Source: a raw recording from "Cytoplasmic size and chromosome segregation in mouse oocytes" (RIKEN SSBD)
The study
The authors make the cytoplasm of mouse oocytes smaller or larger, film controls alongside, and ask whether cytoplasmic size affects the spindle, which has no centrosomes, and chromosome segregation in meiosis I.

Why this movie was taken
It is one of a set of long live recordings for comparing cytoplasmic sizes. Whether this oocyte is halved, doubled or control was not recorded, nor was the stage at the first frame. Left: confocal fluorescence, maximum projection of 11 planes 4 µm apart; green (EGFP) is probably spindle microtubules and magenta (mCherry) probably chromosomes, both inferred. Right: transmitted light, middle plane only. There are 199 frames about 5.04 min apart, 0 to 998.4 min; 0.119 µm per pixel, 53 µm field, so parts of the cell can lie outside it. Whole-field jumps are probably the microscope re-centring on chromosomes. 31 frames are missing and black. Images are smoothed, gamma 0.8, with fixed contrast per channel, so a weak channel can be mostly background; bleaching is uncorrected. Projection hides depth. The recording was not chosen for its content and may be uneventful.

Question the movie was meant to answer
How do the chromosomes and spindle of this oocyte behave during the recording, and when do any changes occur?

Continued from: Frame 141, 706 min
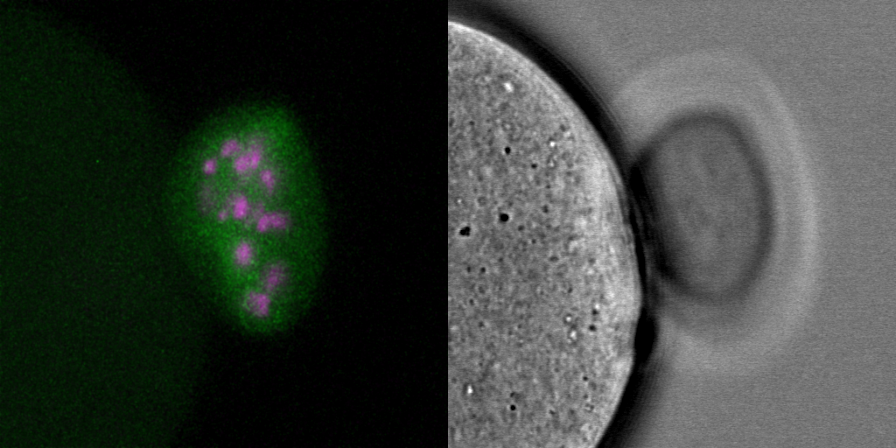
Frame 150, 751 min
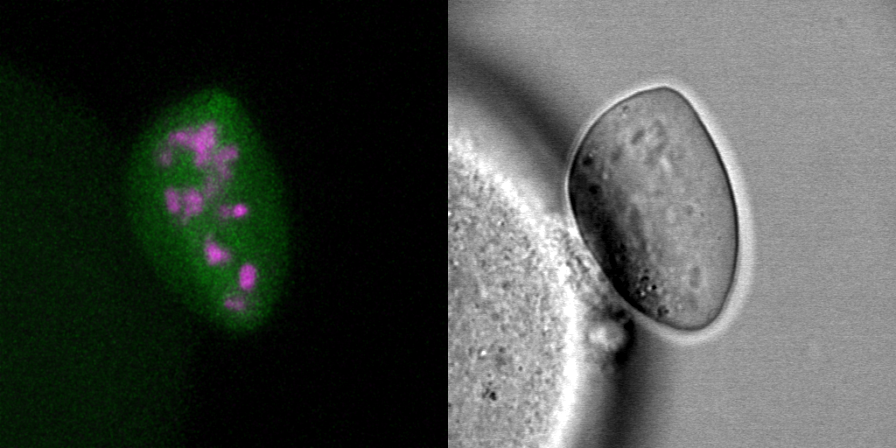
The polar body's chromosomes have largely stopped dispersing, and no spindle is re-forming around them. From 716 min they hold nearly the same relative positions, spanning about 22-23 µm, with several at the narrower end nearest the bleb and a looser group at the other. Their edges blur and sharpen between neighbouring frames, so the clumped look of the latter group at 751 min is not clear evidence of decondensation, and no nucleus is visible. The microtubule marker is diffuse, without fibres or poles. Probably few kinetochore microtubules remain to move or align the chromosomes, although weak ones could be missed.

The polar body keeps a smooth, intact outline, about 19 by 29 µm after lengthening by 1-2 µm since 711 min. Dark granules, probably vesicles or other organelles, cluster on its oocyte-facing side. The small round body beside its base persists.

The oocyte's chromosomes stay out of view. The polar body is now in sharp focus while the oocyte's edge blurs, which supports the imaged planes having shifted toward the polar body. Meiosis II progress therefore cannot be followed.

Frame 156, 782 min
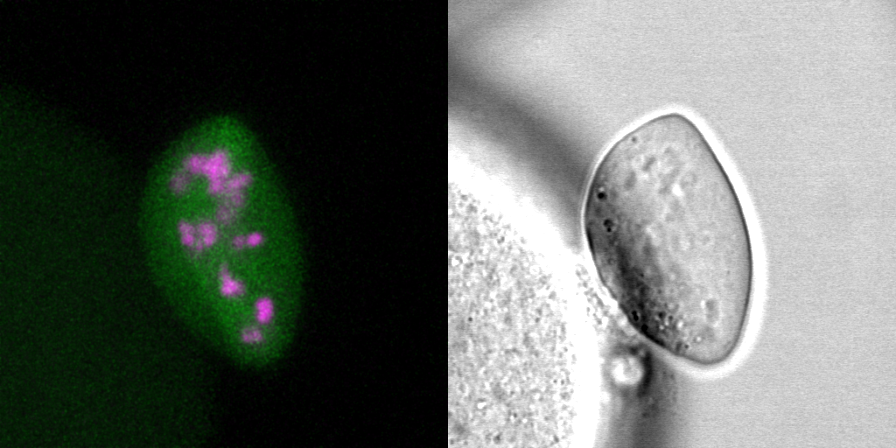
The polar body changes only slowly, with its chromosomes carried in the cytoplasm and no spindle re-forming. Over these 31 min the same clusters keep their order, and their span and the cell's length each grow by only about 1 µm, to about 24 and 30-31 µm. Moving together in this way suggests that the chromosomes are being stretched along with the cell rather than pulled. The clusters' detailed shapes alternate between two recurring views, so those differences reflect focus or depth. This also supports the earlier reading that blurred clumps at 751 min were not decondensation.

The forces that first dispersed the chromosomes therefore seem largely spent. Without effective microtubule pulling, bodies this large probably diffuse very slowly through crowded cytoplasm. The microtubule marker stays diffuse, and no nucleus appears, so the polar body has neither visibly organized a second division nor entered an interphase-like state.

Its outline remains smooth, without fragmentation or collapse, so there is no visible sign of degeneration. The oocyte's chromosomes remain out of view, leaving its meiosis II state unknown.

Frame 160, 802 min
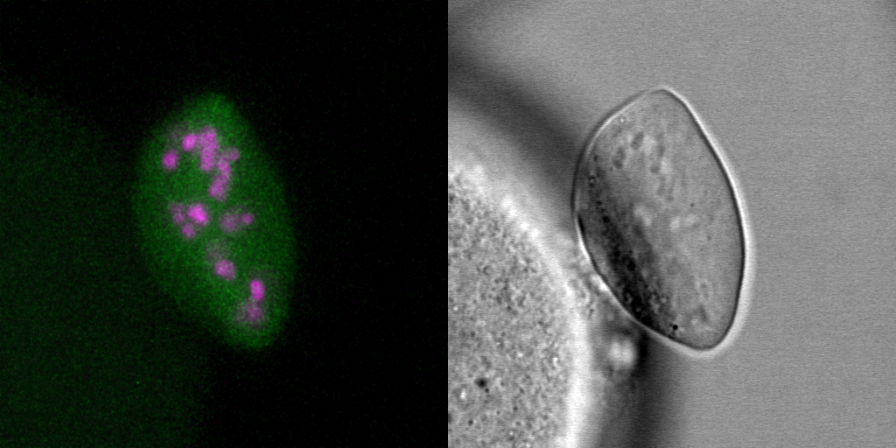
The polar body remains unable to organize a spindle, with its chromosomes drifting only as fast as the cell lengthens. The groups keep their order from 782 to 802 min while their span creeps from about 24 to 25 µm and the cell from 30.6 to 31.2 µm. That is small enough for passive stretching, so no effective microtubule pulling is evident after roughly 50 min of very slow movement. The microtubule marker stays diffuse.

At 802 min the group farthest from the small round body resolves into several separate, compact bodies about 2 µm across. The oocyte's granules and the polar body's edge also change in focus, so a shift in depth explains this better than chromosomes condensing or moving apart. The clearer view does strengthen the case that these chromosomes are still condensed individually and not enclosed in a nucleus. Residual CDK1 activity could maintain that state, though chromosomes might also simply persist in a cell too inactive to remodel them.

The polar body stays intact, about 19 by 31 µm. The oocyte's chromosomes remain out of view.

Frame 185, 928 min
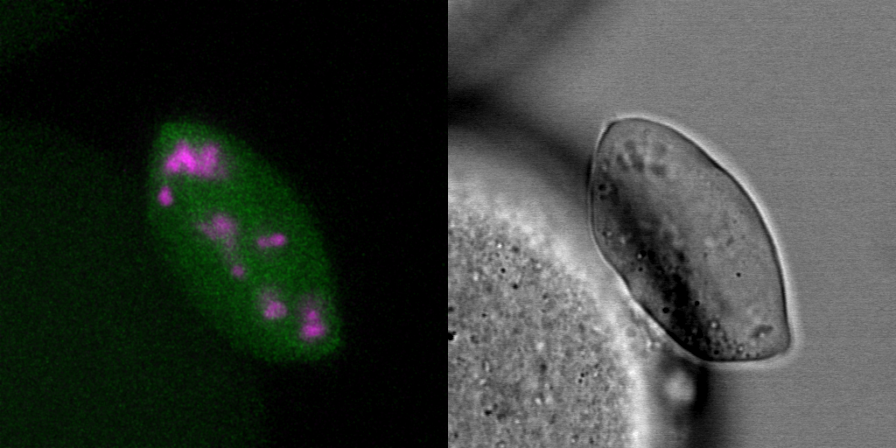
The polar body keeps lengthening and carries its chromosomes with it, but it is not dividing or building a spindle. It goes from about 19 by 31 µm at 802 min to 18 by 34 µm, continuing at the earlier pace until about 890 min and then levelling off by 928. A corner forms at its end near the small round body, appearing by 867 and sharp by 908 min. Cortical tension or adhesion to the oocyte could shape it; rolling or flattening could contribute, because its projected area also grows slightly. Squeezing by a zona pellucida is unlikely, since no zona is visible around this polar body.

The chromosome groups keep their order while turning with the cell, and their span grows from about 25 to 29 µm. The farthest group gathers near its tip and a small body separates from the middle group by 908 min, so local rearrangement continues. With no microtubule fibres visible, passive cytoplasmic deformation is more likely than spindle pulling.

The clumps remain compact without a nucleus, and the outline is intact. The oocyte's chromosomes stay out of view.

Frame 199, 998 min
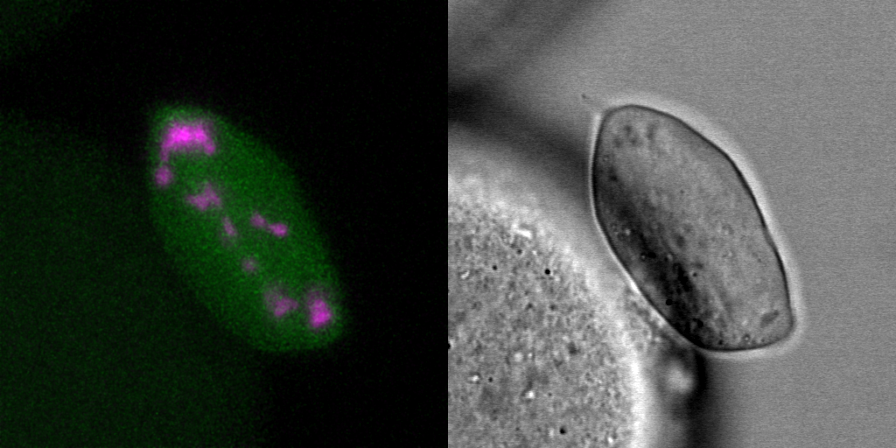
The polar body ends the recording intact and unable to organize a second division, with its chromosomes still drifting locally. Its size barely changes, at about 18 by 35 µm, but the angular edge facing the oocyte smooths into a curve between 938 and 988 min, probably as cortical tension or contact with its surroundings shifts. A thin thread at its far tip, clear by 988 min, may be a membrane tether or retraction fibre, though it could simply have come into focus.

The chromosome groups keep their order while their span reaches about 31 µm, now growing faster than the cell itself. The middle group loosens into a chain of small bodies, and the farthest becomes a compact arch. With no fibres or poles visible, passive cytoplasmic movement remains likelier than spindle pulling. No nucleus appears.

The oocyte's chromosomes never return to view. The record therefore supports one asymmetric meiosis I, with separation between 519 and 529 min, and entry into meiosis II, but not the oocyte's later state.

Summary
A mouse oocyte builds a spindle without centrosomes, aligns its bivalents, then discards one set of homologues in a small polar body. This oocyte began in prophase I arrest, and its nuclear envelope broke down between 20 and 25 min, probably through CDK1 activation. By 106 min a microtubule mass carried bivalents on its surface. The spindle reached about 36-40 µm (156-202 min), then shortened to about 27 µm by 262 min as bivalents congressed and the spindle drifted toward the cortex. They formed a plate by 388 min, which loosened from 429 min and was tight again by 479. Homologues separated between 519 and 529 min, probably after separase cleaved arm cohesin. With the spindle lying along the cortex, two lobes bulged at 534 min; one became the polar body, and the other flattened as the spindle rotated by 555 min. The microtubule bridge thinned to a thread and was lost by 640 min. The oocyte rebuilt a meiosis II spindle by 650 min without forming a nucleus. The polar body's chromosomes first lay in a band, scattered by 706 min, and remained compact, without a visible spindle or nucleus, to 998 min.

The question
The movie answers this partly: clearly for meiosis I, poorly for meiosis II. Envelope breakdown (20-25 min), spindle assembly (50-106), congression (156-262), the metaphase plate (388-519), homologue separation (519-529), furrowing and rotation (534-605) and loss of the microtubule bridge (635-640) are well ordered. Anaphase came about 8.3 h after breakdown, with no obvious lagging chromosome, but chromosomes cannot be counted to prove equal segregation. Frames at 650-691 min show a meiosis II spindle becoming orderly; metaphase II is only likely. From 706 min the oocyte's chromosomes are out of view. The visible cortex fits a circle about 70 µm across, near a normal mouse oocyte (70-80 µm, PMC4728387); halving or doubling its volume would give about 56 or 90 µm. So it is probably unaltered in size, though this rests on partial arcs, and one movie cannot show an effect of cytoplasmic size.

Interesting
1. The polar body's chromosomes lose their band and scatter, although its diffuse microtubule-marker signal exceeds the oocyte's cytoplasm. Two other oocytes in this dataset also scatter their polar body chromosomes, so this is not peculiar to one cell. It may inherit spindle material yet lack active assembly factors or organizing centres; the cause is uncertain. Test: image CDK1 activity, tubulin and pericentrin in polar bodies.

2. The plate loosens and re-forms about 40-100 min before separation, while the whole spindle turns by about 20 degrees and back. Unstable attachments or weakening cohesion could explain it, but the changed viewing angle lowers confidence. Test: track kinetochores in 3D with a MAD2 or securin reporter, and perturb Aurora B/C.

3. Two cortical lobes form over the separating sets, and only one survives. This resembles the twin protrusions and spindle rotation known from meiosis II (PMC8448345), whereas another study reports that the meiosis I spindle approaches the cortex pole first (PMC6168559). Twin bulges also appear in other recordings here. What picks the surviving lobe is not shown. Test: image RhoA, Cdc42 and actin while the spindle is held parallel or perpendicular to the cortex.

4. The polar body elongates steadily from about 19 by 28 µm at 711 min to 18 by 34 by 890, then slows. No zona is visible around it, so cortical tension or adhesion is more likely than squeezing; rolling remains possible. Test: 3D membrane imaging with myosin inhibition.

